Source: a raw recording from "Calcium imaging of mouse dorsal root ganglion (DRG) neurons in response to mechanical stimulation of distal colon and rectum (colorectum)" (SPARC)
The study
The authors image whole DRGs still connected to the colorectum ex vivo, applying mechanical stimuli (distension, mucosal shear) and then chemicals, to characterise colorectal sensory neurons and map where they lie.

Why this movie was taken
It is one of many recordings across mice, ganglia and stimuli, not chosen for what it shows. It films the L6 DRG of a female mouse, 20.1 weeks, zymosan group (treatment not detailed). VGLUT2 sensory neurons express GCaMP6f (brighter when calcium rises); widefield. The stimulus, read from the file name, is fluid flow along the colorectal lining (20-30 ml/min in the protocol); onset times are not recorded. Only a small share of the ganglion's neurons serve the colon. Top: fluorescence as deposited, reduced in size. Bottom: same field, aligned, each spot's rise over baseline relative to its surroundings (black none, white 5%), lightly smoothed; it hides field-wide changes, and focus shifts, movement or debris can light it up. Rings or crescents when tissue shifts are probably dust. 175 frames, about 35 s (timed from this mouse's other recordings); one frame in 12 kept, so brief events can be missed. Scale unknown.

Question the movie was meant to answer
Do any neurons in this ganglion change calcium during mucosal shear, and if so which, where and when?

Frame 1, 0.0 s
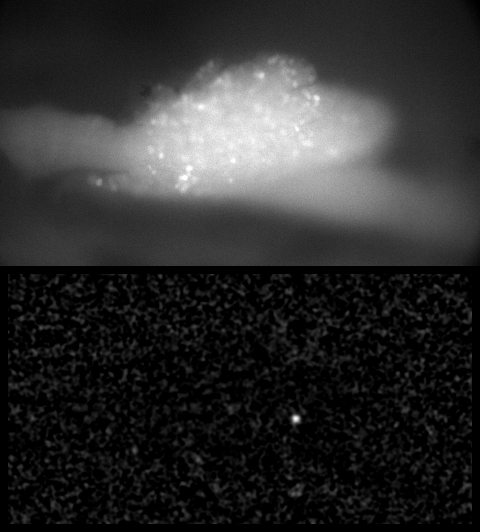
The L6 dorsal root ganglion houses the cell bodies of sensory neurons, each with one axon branch running to the periphery and another to the spinal cord. The packed somata form the swollen centre here, and paler axon bundles leave at both ends. A minority of these neurons reach the colorectum. When flow shears the mucosa, mechanically gated channels in their endings should depolarise them, and spikes that invade the soma open voltage-gated calcium channels, so GCaMP6f brightens. Calcium is then pumped out or stored, and the signal decays over a second or so, or longer after sustained firing. The experiment asks which somata report that flow.

Nearly all the ganglion is quiet relative to its baseline. Steadily bright somata, including the cluster at the ganglion's edge, probably differ in GCaMP6f expression, resting calcium, depth or health, so brightness alone does not mean firing. One exception is a compact, soma-sized spot inside the cell-rich region, toward the end where the tissue splits into two trunks. It is already well above its baseline, so a single neuron probably holds raised calcium as recording begins. Without a known flow onset, spontaneous firing, residual calcium from earlier activity and an early shear response all remain possible; its decay or recurrence will help.

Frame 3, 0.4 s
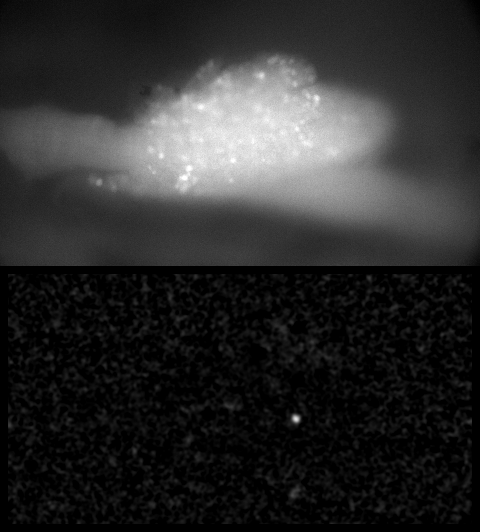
The same neuron still holds raised calcium 0.4 s on. Its soma-sized signal stays in place and stands well above baseline, perhaps slightly weaker than at the start, though the drop is too small to call a decay. A fixed, compact source fits one cell body better than drifting debris. The lack of a clear fall over this interval is uninformative by itself, because GCaMP6f signals in DRG somata commonly outlast the spikes by longer than this. Continued firing would keep calcium entering, while slow clearance after an earlier burst would look much the same so soon.

No other soma has clearly joined it, so there is no sign yet of a group of afferents recruited together by flow. The faint, diffuse patches near the ganglion's upper edge and at the margin of the lower trunk are not soma-shaped and probably reflect slight tissue movement. Whether shear drives the active neuron remains open.

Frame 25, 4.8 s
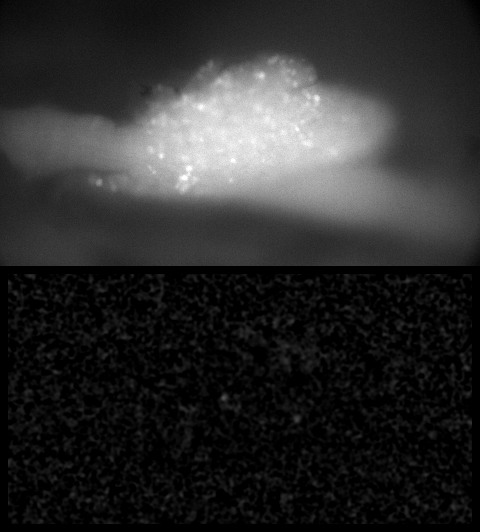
The active neuron is returning to rest. Its calcium signal stays high until about 1.8 s, then falls steadily to barely above background by 4.8 s, without moving or visibly rebounding. Firing has therefore probably stopped or become sparse, leaving membrane pumps, the endoplasmic reticulum and mitochondria to remove calcium faster than it enters. The fall takes about three seconds, longer than GCaMP6f itself usually needs to release calcium, so it more likely reflects slow clearance from a large soma or a tapering spike train. A fixed soma fading while its surroundings hold steady also argues against drifting debris.

Adaptation to continuing shear could produce this decay, as could the end of a spontaneous burst; without the flow onset, the two look alike. Two faint spots, one in the upper ganglion at 3.4 s and one near its middle now, are too weak and brief to count as responses. No group recruitment is evident.

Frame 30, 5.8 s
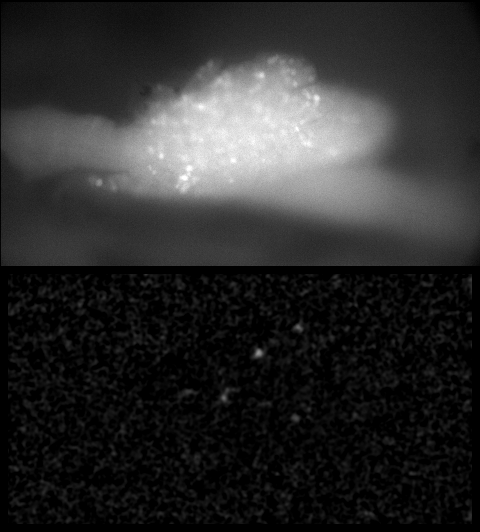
Two further neurons in the upper ganglion have just raised their calcium. Compact, soma-sized signals, one of them at the ganglion's edge, are absent at 5.4 s, already about 2% above their earlier level at 5.6 s and clear by 5.8 s. A short spike burst could let calcium in that fast, and two somata rising together suggest a shared input such as flow reaching the colon. The whole ganglion starts to shift at 5.8 s, one frame after the calcium has begun to rise, so imperfect realignment of bright somata is unlikely to have made these signals. The shift might itself accompany flow onset, pulled through the nerve from the colon, but that is a guess. Calcium signals should evolve smoothly over later frames, whereas shift artefacts should follow the tissue's position.

The first neuron has stopped falling and holds slightly above baseline, consistent with slow clearance or sparse firing. The mid-ganglion spot I called too brief has persisted for a second, so weak activity there is possible, although the streaks now beside it suggest movement.

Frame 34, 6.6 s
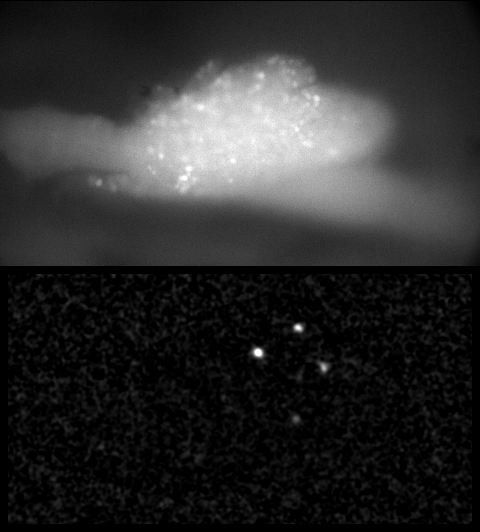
The two upper neurons are genuinely loading calcium, and a third has probably joined them. The more central soma climbs fastest, passing the 5% display limit by about 6.2 s, so a later peak would be hidden. The one at the ganglion's edge rises more slowly and is still rising at 6.6 s. Growth over several frames suggests repeated spikes, each adding calcium before the last is cleared. The third, toward the trunk-side edge of the cell-rich region, emerges at 6.2-6.4 s; its less compact shape makes it less certain.

The mid-ganglion streaks form crescents and fade as the somata brighten, so that spot was probably dust displaced by movement rather than weak activity, and movement alone cannot explain the rises.

Near-synchronous recruitment suggests a common stimulus, plausibly shear, with the stagger reflecting different thresholds or flow reaching separate receptive fields at different times. The first neuron stays only weakly raised, so it is not clearly part of this response.

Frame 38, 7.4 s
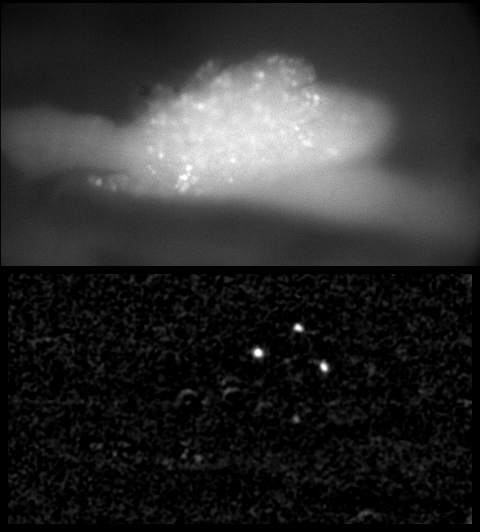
The third neuron, at the trunk-side edge of the cell-rich region, is now a convincing responder. Its signal strengthens steadily from 6.6 s and is compact and near the display limit by 7.2-7.4 s. Much of that rise precedes the stronger tissue shift from about 7.2 s, although the shift may have sharpened its outline. The edge neuron has levelled off at about 11% above its resting brightness. The central soma looks unchanged only because it exceeds the display limit: its fluorescence peaked at nearly 12% about 6.4 s and has already slipped to about 10%. Its firing has probably slowed from an onset burst, while calcium entry still matches or exceeds clearance in the other two. A strong onset followed by a lower, maintained level would fit adaptation to sustained flow.

The first neuron strengthens very slightly, from just over 1% to about 2%, too little and too close to tissue movement to place it in this group. The new crescents mid-ganglion and faint spots over the bright lower cluster appear together with the shift, so they are probably displaced dust and misaligned bright somata, not further recruitment.

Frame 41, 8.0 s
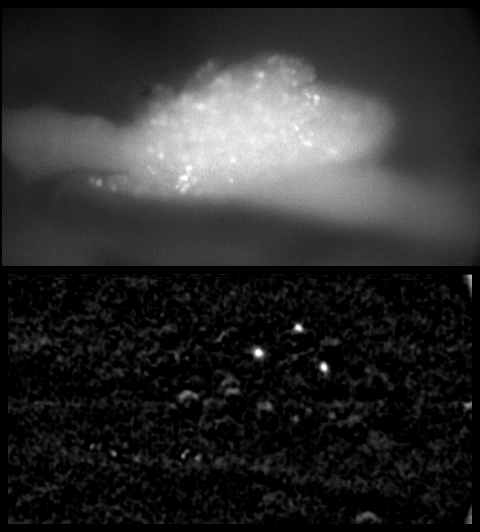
The three recruited neurons keep their calcium high, now more than two seconds after the first two rose, but they are not all at the same stage. The edge soma is unchanged and the trunk-side one is still gaining slightly, so entry and clearance are close to balance there, as ongoing spiking could explain. The central soma continues its slow decline from its early peak, beneath the display limit, although it remains one of the strongest. The first neuron took about three seconds to clear most of its calcium, so slow removal after a shorter burst is still possible.

That first neuron fades slightly toward background while these three stay high, strengthening the view that its activity was a separate event.

A faint, soma-sized signal appears between the edge and trunk-side somata, about 2% by 7.8 s. It arrives as the tissue shifts further, so movement could produce it and it does not yet count as a responder. The paired spots sharpening over the already bright somata along the lower edge strengthen along with the dust crescents, so they are probably misalignment. The colon, still attached by its nerve, might be tugging the ganglion during flow or contraction, but that is a guess.

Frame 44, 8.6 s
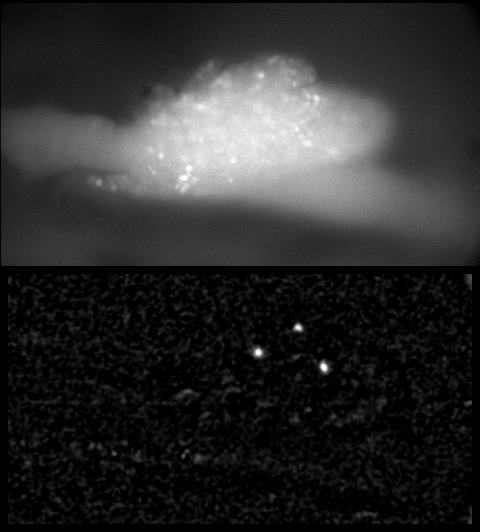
The three recruited neurons still hold high calcium as the ganglion settles back toward its earlier position, which separates their signals from movement. The mid-ganglion crescents and the paired spots over the bright lower-edge somata fade together from 8.2 s, as expected for displaced dust and misaligned cells, so the lower-edge cells are better left out of the responder count. The three somata stay compact and near the display limit.

The trunk-side soma is at its strongest, the edge soma is little changed, and the central soma keeps slipping gently, now about a quarter below its peak. With the first two neurons raised for about three seconds, continued spiking is a reasonable explanation, and slowly adapting afferents under flow would behave this way. Slow clearance is not yet excluded. If the tissue shift was a tug from the colon, these neurons' calcium does not fall abruptly as it relaxes.

The first neuron is nearly lost in the background. The faint signal between the edge and trunk-side somata weakens but has not vanished with the shift. In the lower half of the cell-rich region another soma may be starting to rise, at about 1.5%, too weak to call yet.

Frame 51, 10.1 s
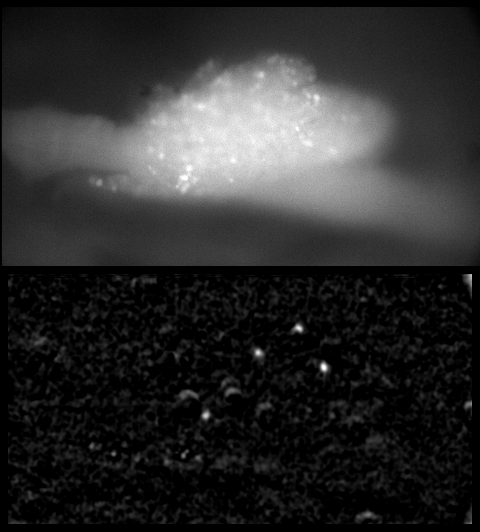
A fourth neuron is now loading calcium, in the lower half of the cell-rich region, away from the upper three and above the bright lower-edge cluster. Its soma-sized signal holds at about 1.5% to 8.9 s, climbs clearly from 9.1 s as the dust crescents become faint, and reaches about 5% by 9.7 s. It therefore began rising while the tissue shift was small, and the renewed shift from 9.7 s cannot explain its start. The gradual climb suggests a spike train. It starts about three seconds after the first two of the group, so it could have a higher threshold, a receptive field that flow reaches later, or independent spontaneous activity.

The central soma continues the slow decline it began soon after its peak, and has now lost about 40% of it. Because the fall spans both calm and shifted moments, slowing spikes through adaptation are more likely than movement. The edge soma is slightly weaker, while the trunk-side one stays high. The faint signal between those two has gone by 9.5 s and does not return with the strong shift at 10.1 s, so brief weak firing there is possible. The lower-edge spots return with the crescents and remain excluded.

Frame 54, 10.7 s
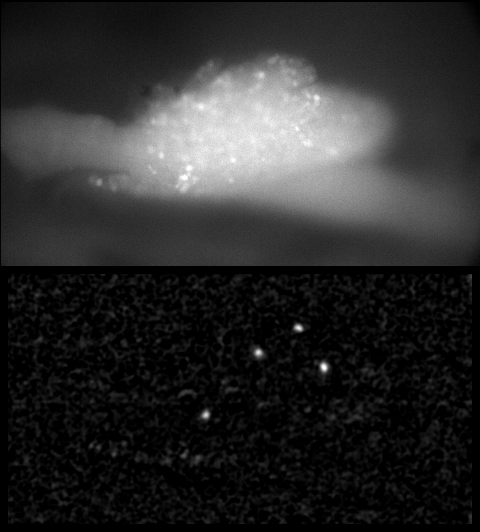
All four active neurons keep their calcium raised as the ganglion drifts back toward its reference position, which strengthens the case for the newest one. The fourth soma, in the lower half of the cell-rich region, stays compact, fixed and about as strong from 10.1 to 10.7 s, while the dust crescents and the spots over the bright lower-edge cells fade together. Its climb has levelled off, so calcium entry and clearance are probably close to balance, as a continuing spike train would allow.

The edge soma looks slightly stronger and tighter once the shift eases, so movement may have exaggerated its slight weakening. The central soma pauses in its decline and holds at about 60% of its peak, which suggests a lower but continuing firing rate rather than a stop. The trunk-side soma remains near the limit. Signals lasting about five seconds in the first two neurons favour sustained firing, plausibly under continuing flow, over one brief burst. No fifth neuron joins.

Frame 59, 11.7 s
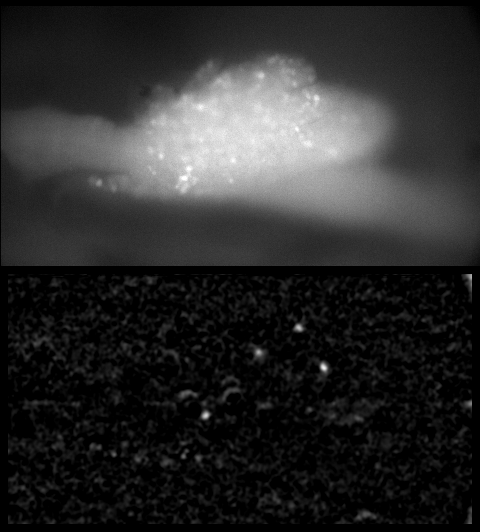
The central soma resumes its decline, from about 7% to 5.5% above rest between 10.7 and 11.7 s, so it now holds about half of its peak signal. It falls while the dust crescents fade and the ganglion sits closer to its reference position, and it stays low when the shift returns from 11.3 s, so sideways movement cannot easily explain the loss. Its spiking has probably slowed further, so pumps and internal stores remove calcium faster than it enters. The edge soma also weakens, to about 8.5%. The whole tissue dims by about 2% between about 10 and 11 s, so a slight focus or illumination change may add to these falls.

The trunk-side soma slips only a little and the fourth neuron holds its plateau, so the group is no longer behaving as one. If all four report shear, this could mean different adaptation rates or flow changing unevenly across their receptive fields. A shared, abrupt end of flow is less likely, though different clearance rates could blur it. The diffuse trunk-side haze and lower-edge spots are not convincing new responders.

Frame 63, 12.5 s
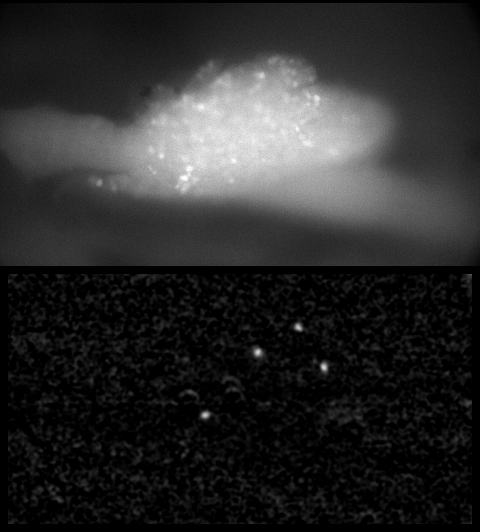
The central soma is loading calcium again, so its decline has been interrupted. Its signal is low and diffuse until about 11.9 s, begins to strengthen by 12.1 s and is compact and clearly brighter by 12.3-12.5 s, back to about 7% above rest. The ganglion is settling back over the same interval, which may sharpen the soma, but the signal was also low at 11.1 s when the shift was small, so movement probably does not explain the whole rebound. Renewed or faster spiking after a lull is more likely. Uneven flow across its receptive field could cause this, as could intrinsically bursty firing.

The trunk-side soma may be slightly weaker by 12.5 s, too little to call decay, while the edge and fourth neurons remain clearly raised. The lower-edge spots nearly vanish as the shift eases, supporting their exclusion, and no fifth neuron joins.

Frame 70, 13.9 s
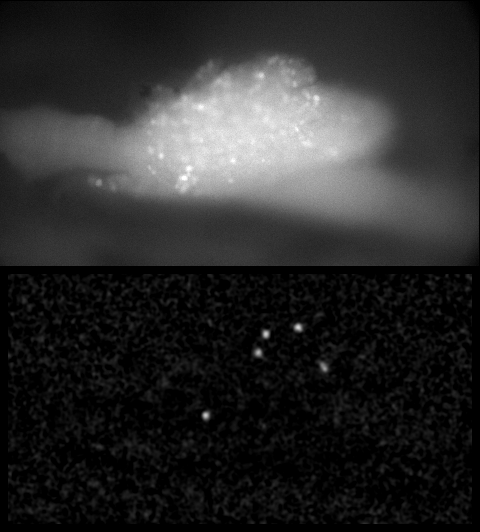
A fifth neuron is now loading calcium, beside the central soma on the side nearer the ganglion's upper edge. Its compact signal emerges at about 12.9 s, is clear but little changed at 13.3-13.5 s, then strengthens through 13.7 s to become bright at 13.9 s. It gains most as the dust crescents vanish and the ganglion settles, opposite to the artefacts seen earlier, so a spike train is more likely than misalignment. It rises about seven seconds after the first two, which could reflect a higher threshold, late-reached endings or spontaneous firing.

The central soma's rebound peaks at about 13.1 s, then it dims by 13.9 s while its neighbour climbs. That opposite change argues against a shared focus shift, and the soma may again be firing intermittently. The trunk-side soma has also weakened, more clearly than at 12.5 s, so calcium removal probably now exceeds entry there. The edge and fourth neurons hold their plateaus. Staggered starts and declines suggest each neuron follows its own input or adaptation, though shear could still drive them all.

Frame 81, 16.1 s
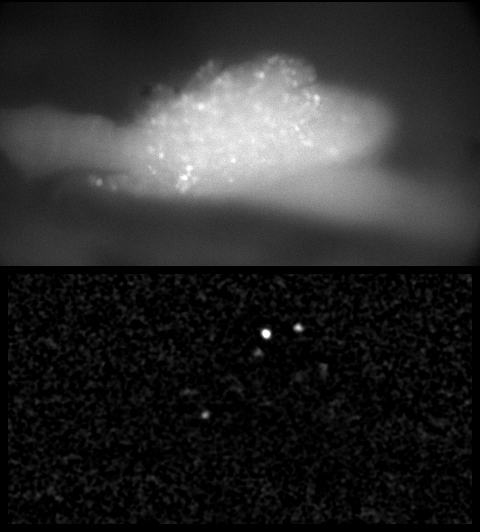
The fifth neuron keeps loading calcium while three of the others lose some of theirs. Its signal passes the display limit by about 14.3-14.7 s and is still climbing slowly at 16.1 s, to nearly 14% above rest, including when the dust crescents are absent, so it is a convincing responder. More than three seconds of net loading suggests a sustained spike train.

The central soma holds until about 14.9 s, then drops by about a third to 16.1 s. It looks almost cleared, yet it remains more than 4% above its level before the group rose, so firing has probably slowed rather than stopped. The drop persists when the soma is compared only with tissue that excludes its bright neighbour. The trunk-side soma fades toward background, and the fourth neuron slowly leaves its plateau. Both keep falling with the ganglion near its reference position, so reduced spiking and net calcium removal are more likely than movement.

The edge soma stays raised, about ten seconds after its onset. If flow continues, this mix would fit different adaptation rates; if it has ended, the fifth neuron's rise needs another drive or spontaneous firing. No sixth neuron joins the group.

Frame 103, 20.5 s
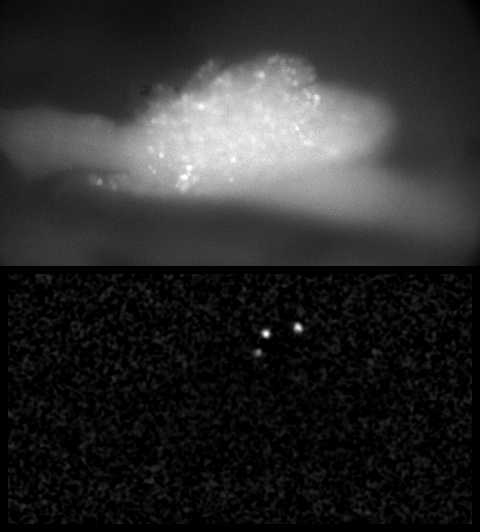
The active group is narrowing to three neurons in the upper ganglion. The fourth neuron falls to a trace by 18.3 s and nearly into background by about 20 s, so its spiking has probably stopped or become sparse, letting pumps and stores restore resting calcium. The trunk-side soma nears background by about 17.7 s, then rises again briefly at 18.5-19.3 s, a small compact signal that suggests a few late spikes.

The central soma is fluctuating strongly rather than sitting at a weak plateau. It rises to about 6% at 16.7 s, falls below 4% at 17.5 s, recovers to 6% at 18.7 s and again at 20.1 s. Small rhythmic tissue shifts, about every 1.3 s, continue here, but the calcium does not follow them, so intermittent firing is more likely than movement.

The fifth soma looks fixed at the display limit to about 19.7 s, yet its calcium has been falling from about 16 s and is near half its peak by 20.5 s. The edge soma still holds raised calcium, nearly 15 seconds after onset, and is slightly stronger, so it is probably still firing.

Persistent firing would suit slowly adapting afferents under continued flow, which the rhythmic shifts may also reflect, but the stimulus itself is not seen. No sixth neuron joins the group.

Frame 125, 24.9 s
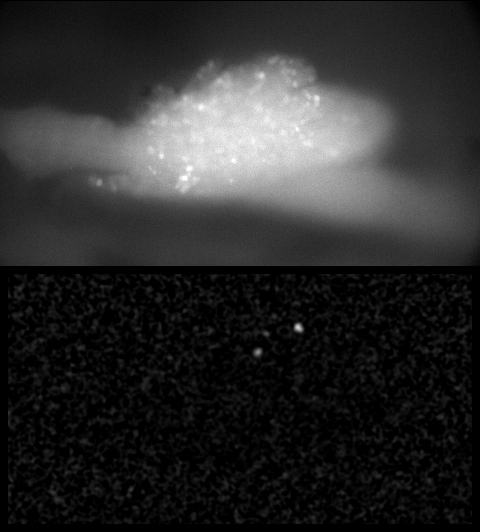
The fifth neuron finishes a long decline, leaving the edge and central somata as the main active cells. Its signal drops below the display limit early in this interval and is down to a trace by about 24.1 s. It has taken roughly eight seconds to fall from its peak, much slower than the first neuron's three, so its spike train probably tapered off gradually instead of stopping at once.

The central soma behaves differently: it dips to about half its recent level at 21.3-21.5 s, doubles by 22.5 s, then stays raised with small fluctuations. Although it looks almost silent at the dip, it remains about 3% above its original level. Faint dust crescents mark slight movement at both 21.3 and 22.7 s, yet the soma is dim at one and bright at the other, so renewed spiking is more likely. Its fading neighbour does not explain the rebound, which persists when that neighbour is left out of the comparison. This further rebound favours intermittent firing.

The edge soma remains raised about 19 s after onset, consistent with continued firing. The ganglion still shifts slightly and rhythmically. Whether shear drives these two cells is not shown directly, and no sixth neuron joins the group.

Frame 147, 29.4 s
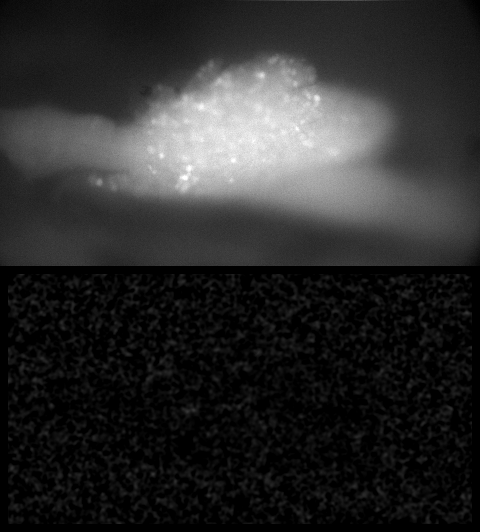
The last two active neurons lose their drive together. The edge soma holds steady at 8-9% and the central one at about 6% until 27.8 s, then both begin to fall within about 0.2-0.4 s of each other. By 29.4 s each is down to about 3% above its level before the group rose, so calcium is still being cleared even though little stands out. Spiking has probably stopped or become sparse in both, letting pumps and stores outpace entry.

The small rhythmic shifts of the ganglion, present since the early part of the response, make their last visible excursion at about 27.4 s, just before this fall. Movement ending and two neurons falling silent at nearly the same moment points to the end of a shared mechanical drive, plausibly the flow, although the flow is not seen.

A weak compact signal between the edge soma and the lower trunk side builds from about 25.3 s to 2% at 27.4 s and fades with the others, at the place where a faint signal appeared at 7.6-8.9 s. It clearly exceeds local flicker, so a seventh, weakly active neuron is probable. The fifth neuron's trace also disappears.

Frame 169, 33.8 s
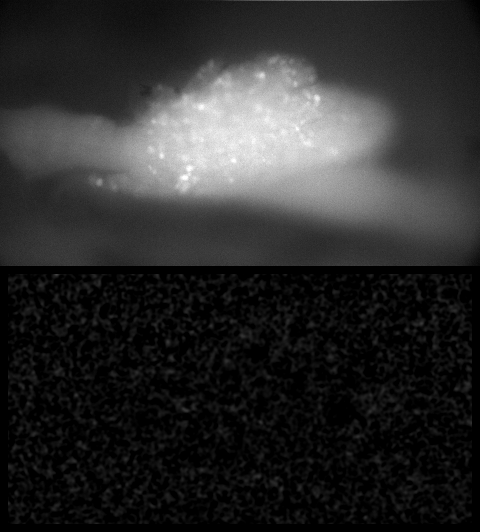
The ganglion settles toward rest as the last two neurons finish clearing calcium. The central and edge somata decline slowly from about 3% to 1% over these 4.4 s, after the faster fall before it. A fast then slow recovery is usual for calcium in DRG somata, where two exponentials fit the decay best (PMC6709205). The central soma does not rebound, although its earlier dips reversed within about a second, so this looks like a real stop or a drop to very sparse firing. At 33.8 s the edge soma jumps by about 2% in one frame, too little to stand out strongly but in the right place, so an isolated spike or two is possible. The faint mid-ganglion trace lies where the dust crescents appeared and only flickers, so it is not a new response.

The ganglion also no longer shifts rhythmically. Lasting quiet in both cells with a still tissue fits the loss of a shared drive such as flow better than chance, but adaptation could contribute. The movie therefore supports five neurons active in a staggered group from about 5.6 s, one active earlier and one weak, probable cell. Calling them shear afferents still needs the flow timing and repeat trials.

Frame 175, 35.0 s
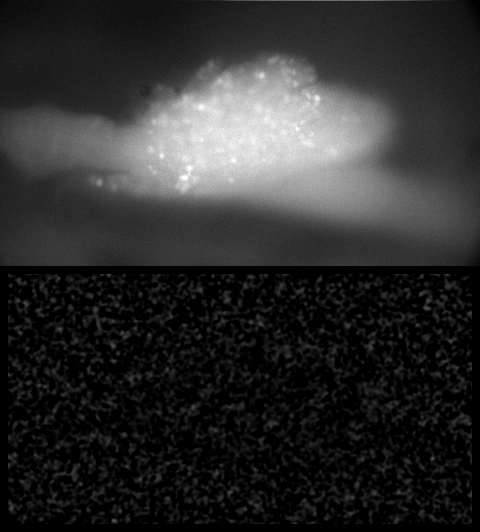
The ganglion ends the recording close to rest. The central soma and the other earlier responders stay quiet to 35.0 s and no new neuron joins. The central soma has now gone about seven seconds since it began to fall, far longer than its earlier pauses, which adds to the case that its spiking really stopped or became very sparse. The edge soma is less silent: after its jump at 33.8 s it drops within half a second and rises once more, briefly, at about 34.6 s, each time by only about 2%. Changes that small and short could be single spikes in a cell with little remaining drive, but they are close to the noise. The coarser flicker at 35.0 s covers the whole field, including areas outside the tissue, so it is noise rather than faint firing.

The quiet does not by itself reveal why firing ended. The tissue's rhythmic movement stopped just before the last two neurons fell, so loss of flow is the simplest explanation; adaptation and the end of spontaneous activity are not excluded.

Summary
Sensory neurons in the L6 ganglion carry signals from their peripheral endings toward the spinal cord. Spikes invading a soma admit calcium, which brightens GCaMP6f until pumps and stores remove it. Here one neuron began with raised calcium and mostly cleared it by 4.8 s. From about 5.6 s, a central and an edge soma in the upper ganglion rose together, followed by a trunk-side soma (6.2 s), a lower one (clearly from 9.1 s) and a fifth beside the central soma (12.9 s). The trunk-side soma neared background by 17.7 s with a brief late rise at 18.9 s, the lower one by about 20 s and the fifth by about 24 s after a slow decline from 16 s. The central soma peaked at 6.4 s, sagged and then fluctuated, while the edge soma stayed raised for 22 s. Both began to fall at about 27.8 s and cleared their last calcium slowly. A seventh, weak soma was probably active at 25-28.5 s. Sustained spiking probably maintained the long signals, although calcium reports firing only indirectly.

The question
Yes, some neurons change calcium, and several are probably driven from the colon. Six are clear: one early cell (0.0 s) and a later group of five, four of them in the upper ganglion. The ganglion shifts from 5.8 s, then pulses gently until 27.4 s, probably because flow moves the colon and its nerve; the group starts and ends with that period. In two other shear recordings of this ganglion the movement starts at a similar time (5.6 and about 7 s) and the central soma rises with it again. In a distension recording the edge, central and trunk-side somata rise with successive steps and the fifth late in the strongest one. Cells answering both stimuli are classed as muscular-mucosal colorectal afferents (PMC6513768). The early and lower cells were silent in those three recordings, so spontaneous activity is possible for them. The edge and trunk-side cells were not seen in the other two shear recordings, perhaps because these were focused at other depths. Flow times are still unrecorded and there is no no-flow control.

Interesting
1. The edge soma stays raised for 22 s and stops almost when the tissue movement stops, whereas the trunk-side, lower and fifth somata decline while movement continues. This could reflect slow and faster adaptation, or different local drive. I am confident of the durations, not the cause. Repeated timed flow steps with simultaneous axon recording would separate these.

2. The central soma fluctuates, with dips near 11.5, 17.5 and 21.5 s that never reach rest. The dips do not follow the tissue movement and are not produced by its bright neighbour. Intermittent firing is likely. In both other shear recordings it has an early burst and then a second rise near 25-29 s, around the end of the movement, so it may sense changes in flow. Flow ramps and pulses would test this.

3. The fifth neuron comes late under shear (12.9 s) and late under distension (about 29 s). It may have a high threshold or respond to slow build-up, such as a contraction or a released mediator. I am unsure. Filming the colon, relaxing its muscle with nifedipine and repeating longer stimuli would help.

